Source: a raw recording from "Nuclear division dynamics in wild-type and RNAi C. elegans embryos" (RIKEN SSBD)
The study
A collection of 3D time-lapse DIC recordings of early Caenorhabditis elegans embryos, either wild type or with one gene silenced by RNAi, made to measure nuclear division dynamics.

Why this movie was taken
It is one of several wild-type (N2) recordings in the collection, with no gene silenced and no stimulus during filming. It was not selected for any particular event. Imaging is label-free DIC, so there are no fluorescent markers; contrast comes from differences in optical path within the specimen. The six panels (three across, two down) are six focal planes of the same embryo, 3.5 µm apart, in reading order; they are not six embryos, and a nucleus can pass from one panel to the next. There are 180 frames, 40 s apart, from 0 to 119.3 min of recording; time since fertilisation is not recorded. Scale 0.158 µm per pixel. Anterior is not marked. Each frame was shrunk and divided by its median brightness, so overall brightness changes over time are not meaningful. In this copy 25 frames are missing and appear black. Events between planes or between time points can be missed.

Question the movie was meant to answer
When and where do nuclei divide in an untreated early embryo, and how do their number and positions change over time?

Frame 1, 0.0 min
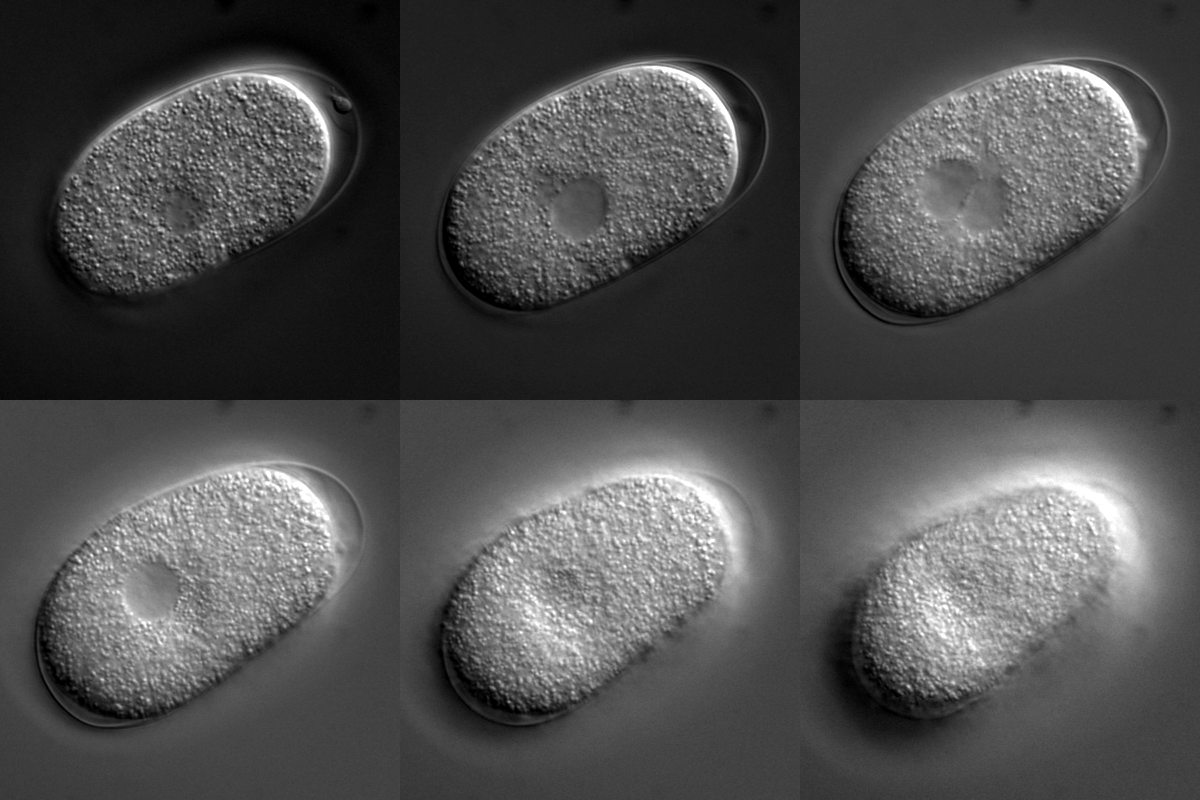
This is a *C. elegans* zygote, a single fertilised cell inside its eggshell. Its cytoplasm is packed with yolk and lipid granules that scatter light, so pronuclei and spindles, which exclude these granules, stand out as smooth areas in DIC. In this species, the oocyte pronucleus normally travels along sperm-derived microtubules to meet the sperm pronucleus in the posterior half. Dynein pulling on those microtubules then centres and rotates the pair and its two centrosomes along the long axis. PAR polarity later displaces the spindle posteriorly, giving a larger AB cell and a smaller P1, whose descendants divide on different schedules. With nothing perturbed, the recording tests that normal timing and geometry.

The zygote has finished pronuclear migration but has not entered mitosis. Two round pronuclei abut in the third plane, while one dominates the second plane and the other the fourth, so the pair is tilted through depth. Both still have crisp outlines, so their envelopes appear largely intact. The pair sits somewhat off centre, away from the end where a small body, probably a polar body, lies beneath the eggshell. Polar bodies usually mark the anterior, so the end nearer the pronuclei is probably posterior, and centring is probably incomplete. The smooth outline shows no pseudocleavage or cytokinetic furrow.

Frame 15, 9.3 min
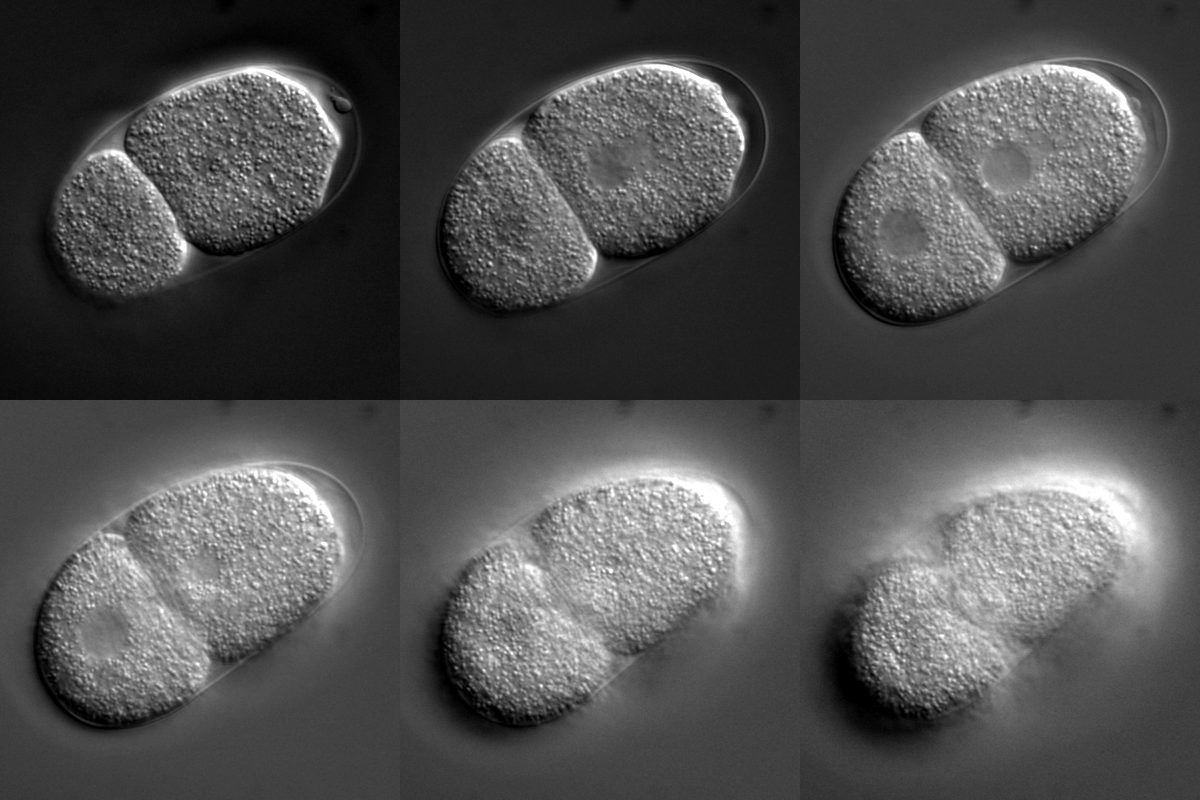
The embryo has completed its first mitosis and asymmetric cytokinesis, and both daughters have returned to interphase. By 1.3 min the pronuclear pair had moved from about two fifths of the way along the cell to near its centre and its outlines were fading, consistent with centring and envelope breakdown. At 3.3 min the round pronuclei were gone, replaced by a faint granule-poor spindle region along the long axis. At 5.3 min the furrow is caught closing: the boundary already spans the deepest planes, while notches on both sides still flank a granule-poor spindle bridge in the second to fourth. By 6.0 min it has cut fully across.

The smaller daughter lies opposite the presumed polar body, supporting that end as posterior and identifying the cells as AB and P1. Stronger dynein pulling on the posterior aster, promoted by GPR-1/2 and LIN-5 in other studies, probably offset the spindle and hence the furrow.

At 6.0 min a small AB nucleus was re-forming near the new boundary. By 9.3 min it had enlarged and moved inward, probably through nuclear import and centrosome-linked microtubule forces. P1 also has a clear round nucleus, and neither cell has visibly entered mitosis.

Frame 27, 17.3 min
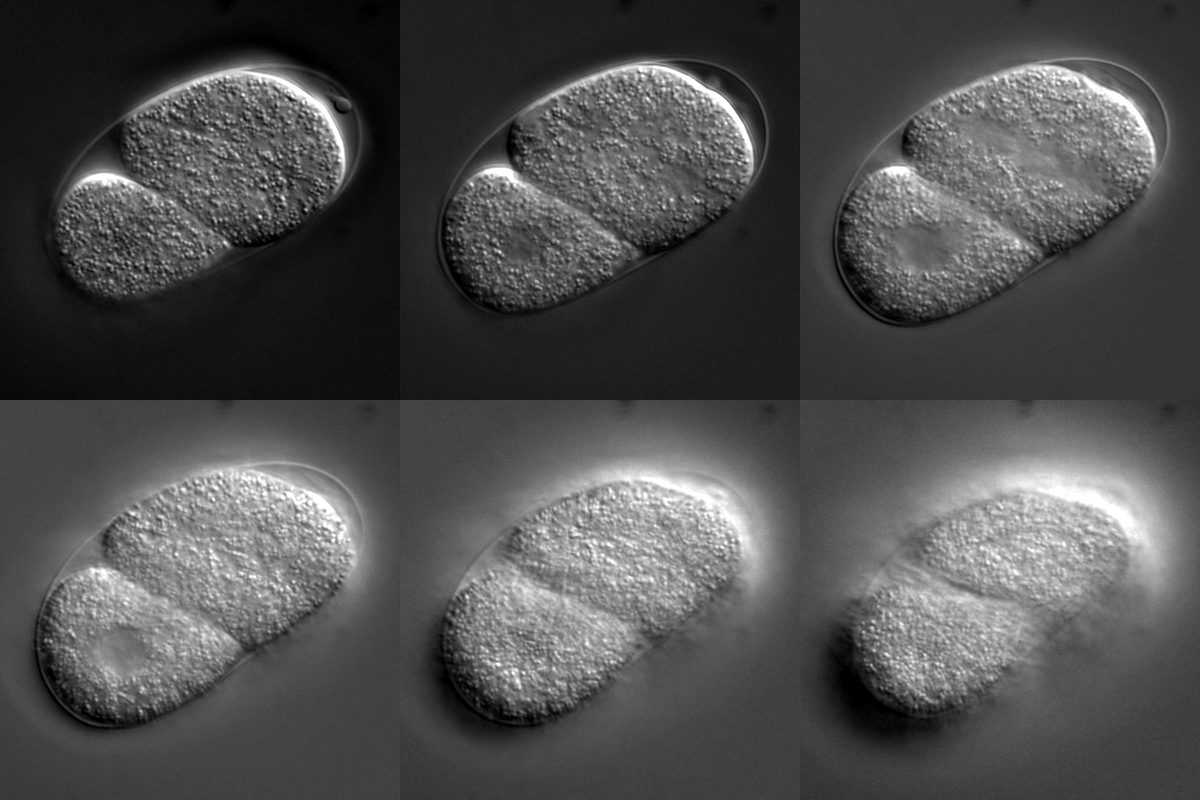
AB has entered mitosis ahead of P1 and reached probable anaphase. Its nucleus swelled and stayed distinct through 14.7 min while the cell rounded and its uneven anterior surface smoothed. By 16.0 min the nuclear outline was dissolving, consistent with envelope breakdown. At 16.7 min a granule-poor band lies across the still-round cell, transverse to the long axis, as expected for AB's spindle before anaphase. At 17.3 min the band is oblique and longer, and AB has stretched with no clear furrow yet.

The spindle's swing and the stretching are abrupt, both falling between 16.7 and 17.3 min. One side of AB now slides posteriorly past P1, tilting their previously transverse boundary. In other studies, spindle elongation inside the confining eggshell and chiral cortical actomyosin flows both accompany this skew (PMC7394549), and the posteriorly displaced daughter becomes ABp, marking the dorsal side.

P1 keeps a recognisable nucleus, though its edge is softer in the third plane, so it is probably in late prophase. This lag fits known asynchrony: AB receives more PLK-1, while checkpoint signalling further delays P1 (PMC7859328). DIC cannot test either cause.

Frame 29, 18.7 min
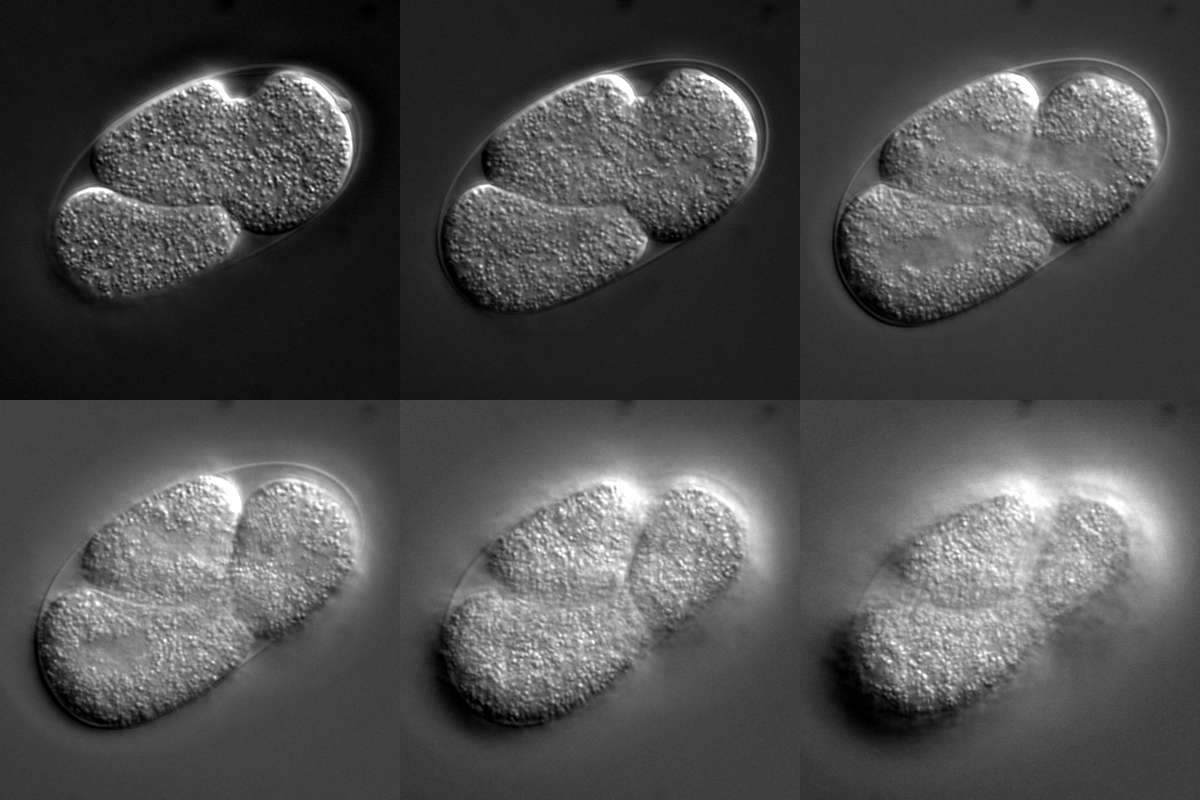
AB is now in cytokinesis, and its furrow closes unevenly through depth. At 18.0 min the surface facing away from P1 indents; by 18.7 min a boundary spans AB in the fourth to sixth planes, halfway in the third, while the first two show only a notch. An actomyosin ring, triggered by RhoA signalling near the spindle midzone, probably drives this. In the *C. elegans* zygote, anillin and septins promote similarly one-sided closure. A granule-poor streak still bridges the forming daughters in the third plane, probably the late spindle.

The posterior daughter, presumptive ABp, has slid further over P1, leaving their boundary nearly parallel to the long axis. P1 bends and extends a lobe beneath AB, probably moulded by its neighbour within the tight eggshell.

P1's round nucleus has given way to an irregular, elongated clear zone, consistent with envelope breakdown and early spindle assembly. P1 thus enters mitosis about two minutes after AB, without a furrow yet.

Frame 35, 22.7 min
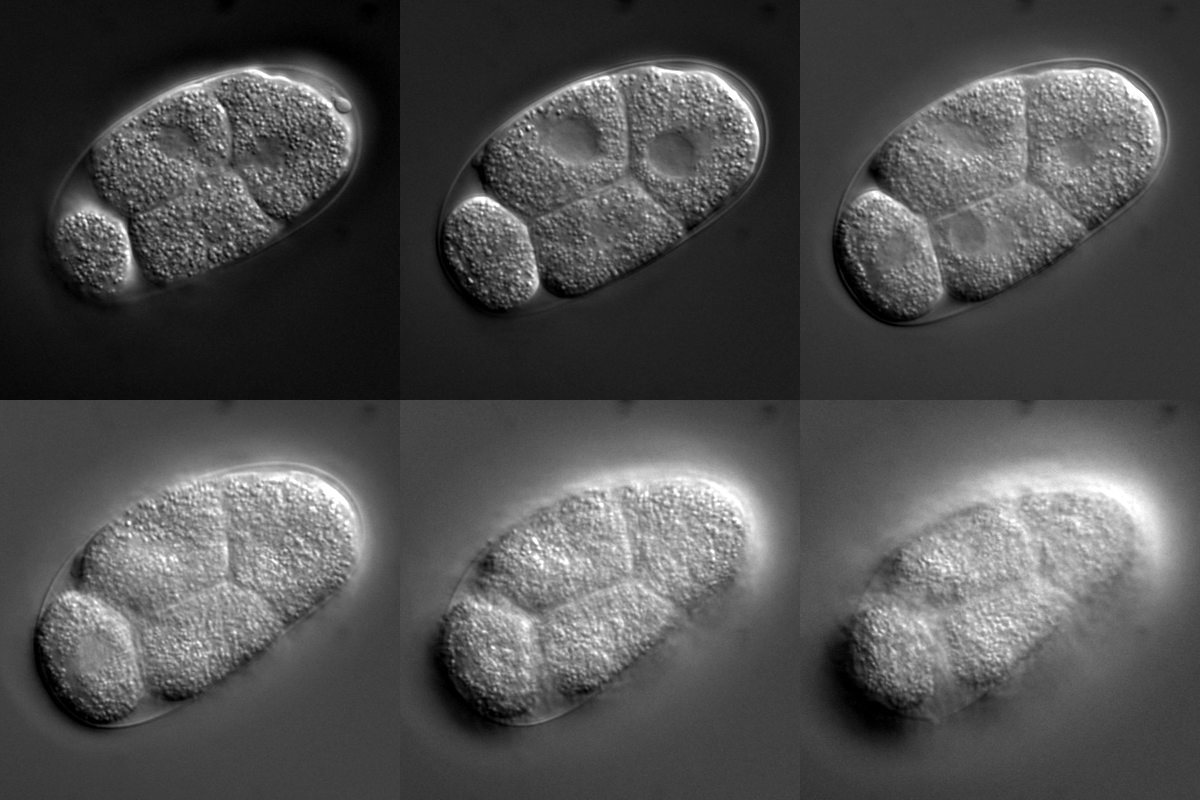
The embryo has completed its second round of cleavage and reached the four-cell stage, with nuclei re-forming. AB's lagging boundary crosses the first two planes by 19.3 min. P1 then furrows at 20.0 min near its posterior end and is divided by 20.7 min, keeping roughly the two-minute lag behind AB. Its smaller posterior daughter is P2 and the larger is EMS, consistent with a posteriorly offset P1 spindle.

The AB daughters' smooth zones become nuclei flanking their shared boundary, which round up and enlarge by 22.7 min, presumably through nuclear import. EMS now has a clear nucleus close to P2, whereas P2 shows only a softer oval zone in the third and fourth planes. Meanwhile, the rounded cells flatten against each other, probably as mitotic cortical tension falls and adhesion spreads their contacts.

P2 touches ABp and EMS but not ABa, supporting the earlier ABp identification. In other studies, these contacts let P2 signal through Notch to ABp and Wnt to EMS; DIC shows only the contacts.

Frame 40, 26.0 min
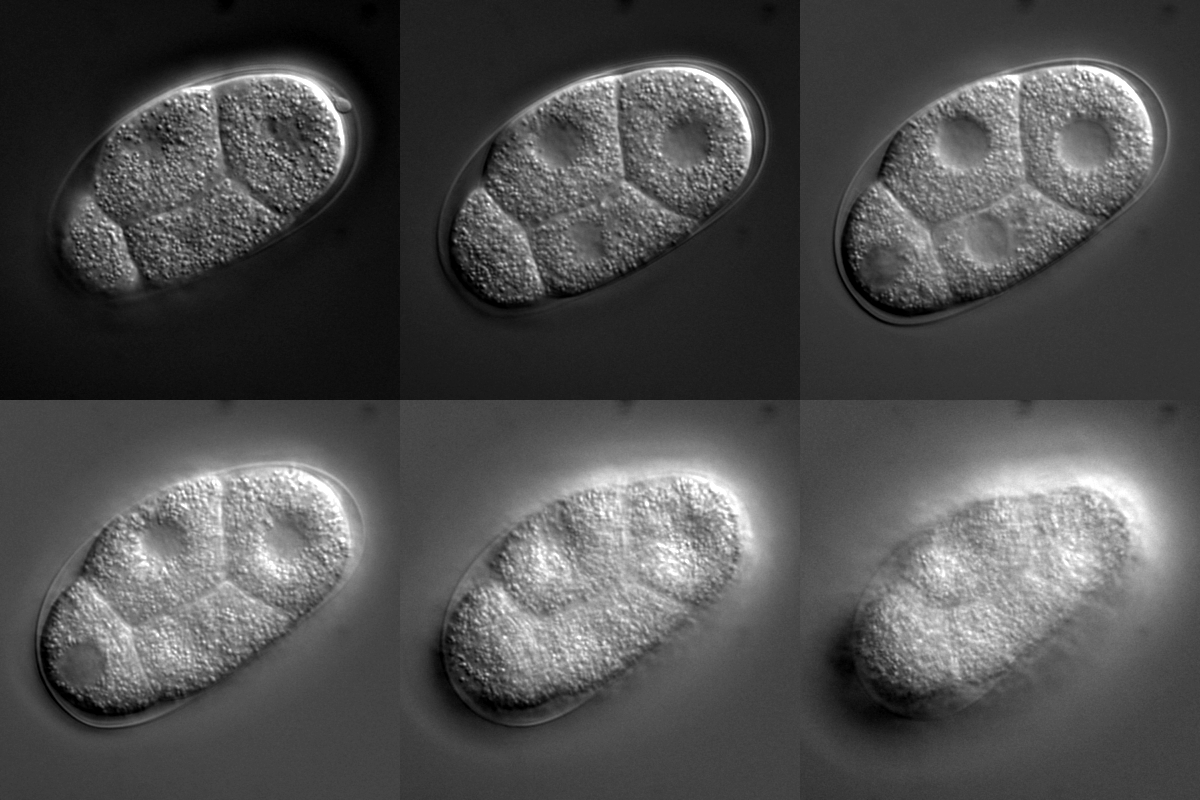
The four cells are in interphase, rebuilding and centring their nuclei while pressing into a tighter cluster. P2 changes most. At 22.7 min it was still a rounded oval with gaps at its corners, but by 26.0 min it lies flat against ABp and EMS and the notches have closed. This is probably delayed post-mitotic relaxation of its cortex plus cadherin-based adhesion, and it enlarges the contacts through which P2 could signal.

P2's soft zone sharpens into a round nucleus by about 24.7 min, trailing its sister EMS and lying toward the posterior side of the cell. The ABa and ABp nuclei enlarge and shift from the second plane into the third and fourth, moving away from their shared boundary. The EMS nucleus also appears in the second plane, so a simple focus drift does not explain this. Microtubule-based centring is likely, though a slight roll of the embryo could contribute.

All four nuclei remain distinct, with no sign of envelope breakdown.

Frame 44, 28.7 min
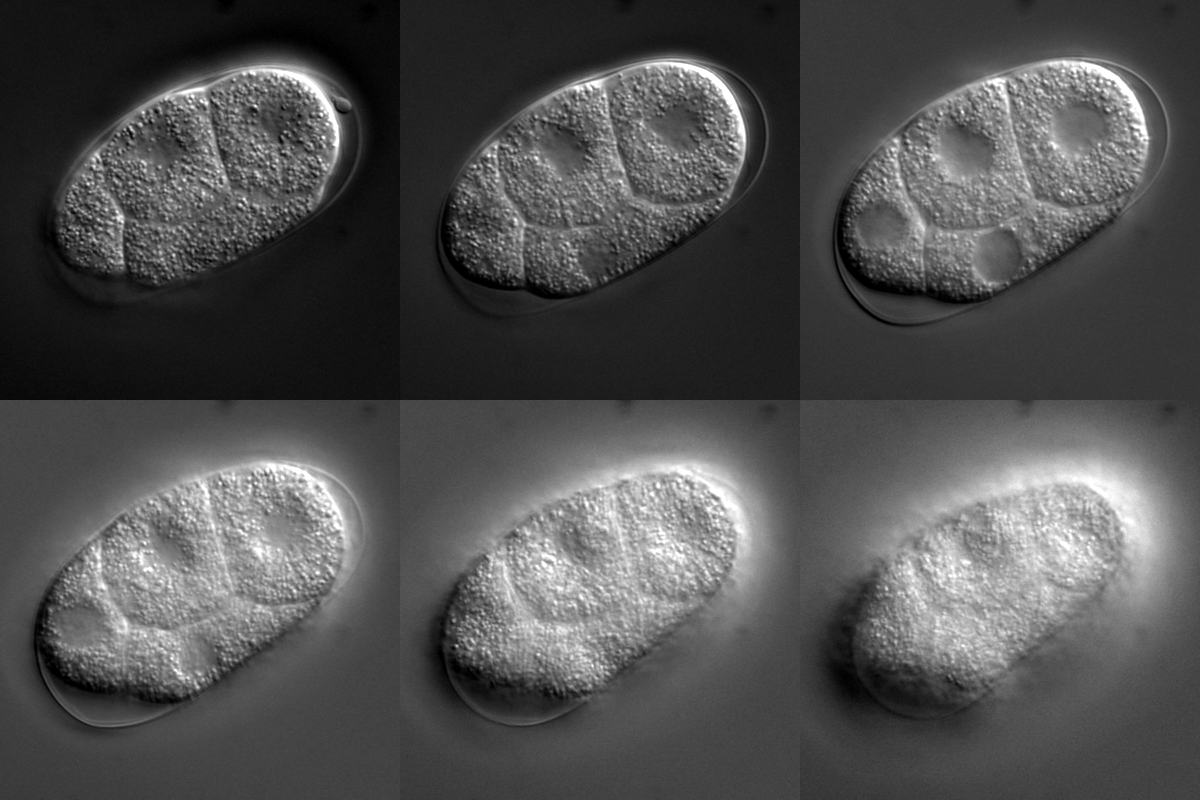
The four cells are still in interphase or prophase, but they are rearranging before the next division. The AB daughters bulge ventrally, and their angular lower edges become convex, most clearly ABa's by 28.0-28.7 min. This is probably early mitotic rounding as cortical tension rises. EMS thins and extends an anterior lobe beneath ABa, either squeezed there or spreading by adhesion.

P2 shifts dorsally along ABp, carrying its nucleus with it, and its boundary with EMS turns more transverse. A space opens beneath the shell at the posterior-ventral end, and a notch forms where P2 meets EMS, so the cluster is changing shape within the shell rather than rolling as one body.

The EMS nucleus moves ventrally toward the free surface, so centring does not describe EMS now; neighbour-driven deformation or centrosome-linked pulling could displace it. ABa's nuclear outline is softer in the third plane at 28.7 min, suggesting late prophase, although a small depth shift could also blur it. The other three nuclei stay distinct, and no envelope has visibly broken down.

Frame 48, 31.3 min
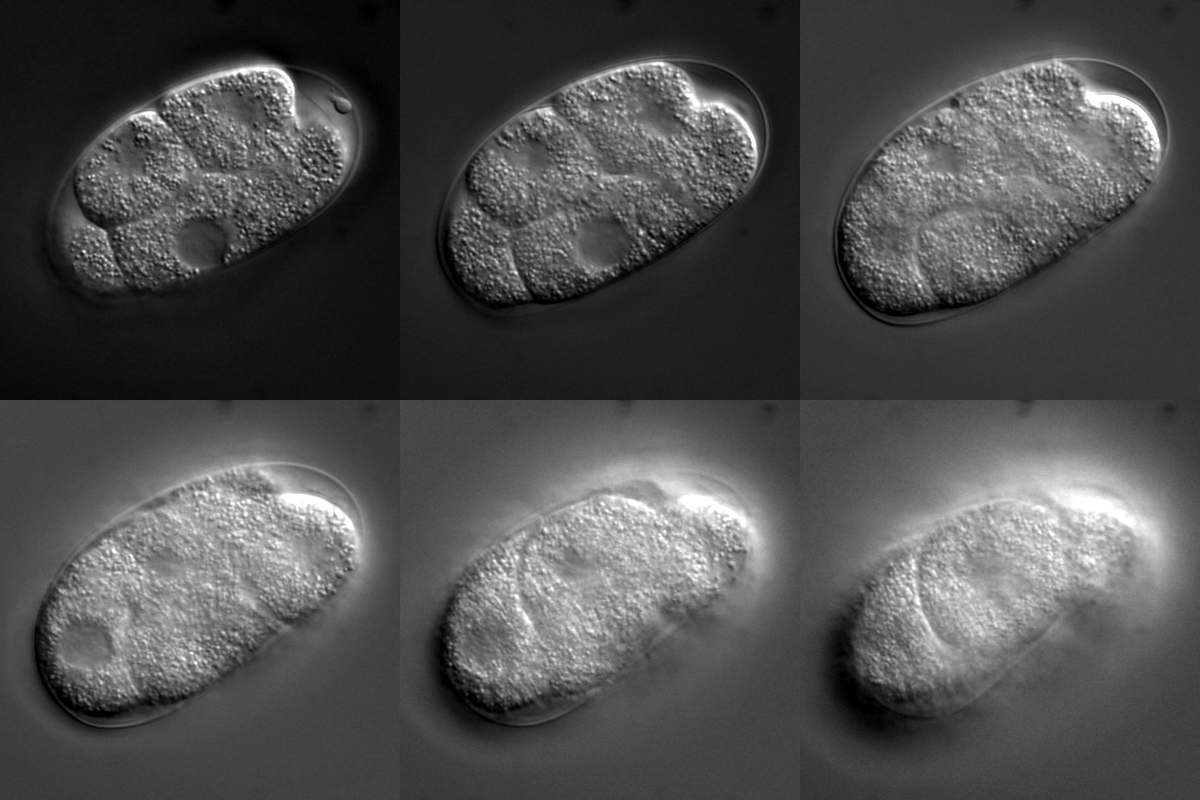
ABa and ABp have gone through mitosis together and are in anaphase or cytokinesis, with spindles running mainly through depth along the left-right axis. Their clear zones shrink and lose crisp edges by 30.0 min. At 30.7 min the boundaries between cells blur in the middle planes, and by 31.3 min AB-derived lobes occupy both shallow and deep planes. A deep anterior notch, probably ABa's furrow, opens between 30.7 and 31.3 min, though complete separation is not visible.

The deeper AB-derived lobes lie farther anterior than the shallower ones. In wild-type embryos, chiral actomyosin flows help skew these spindles, placing left daughters anteriorly, so the deeper lobes are presumptive ABal and ABpl.

EMS and P2 still have intact nuclei, so they lag. The EMS nucleus shifts from the third plane to the first two and P2's into the fourth and fifth, probably pushed by the skewing AB cells. The posterior-ventral gap largely closes as the cells repack.

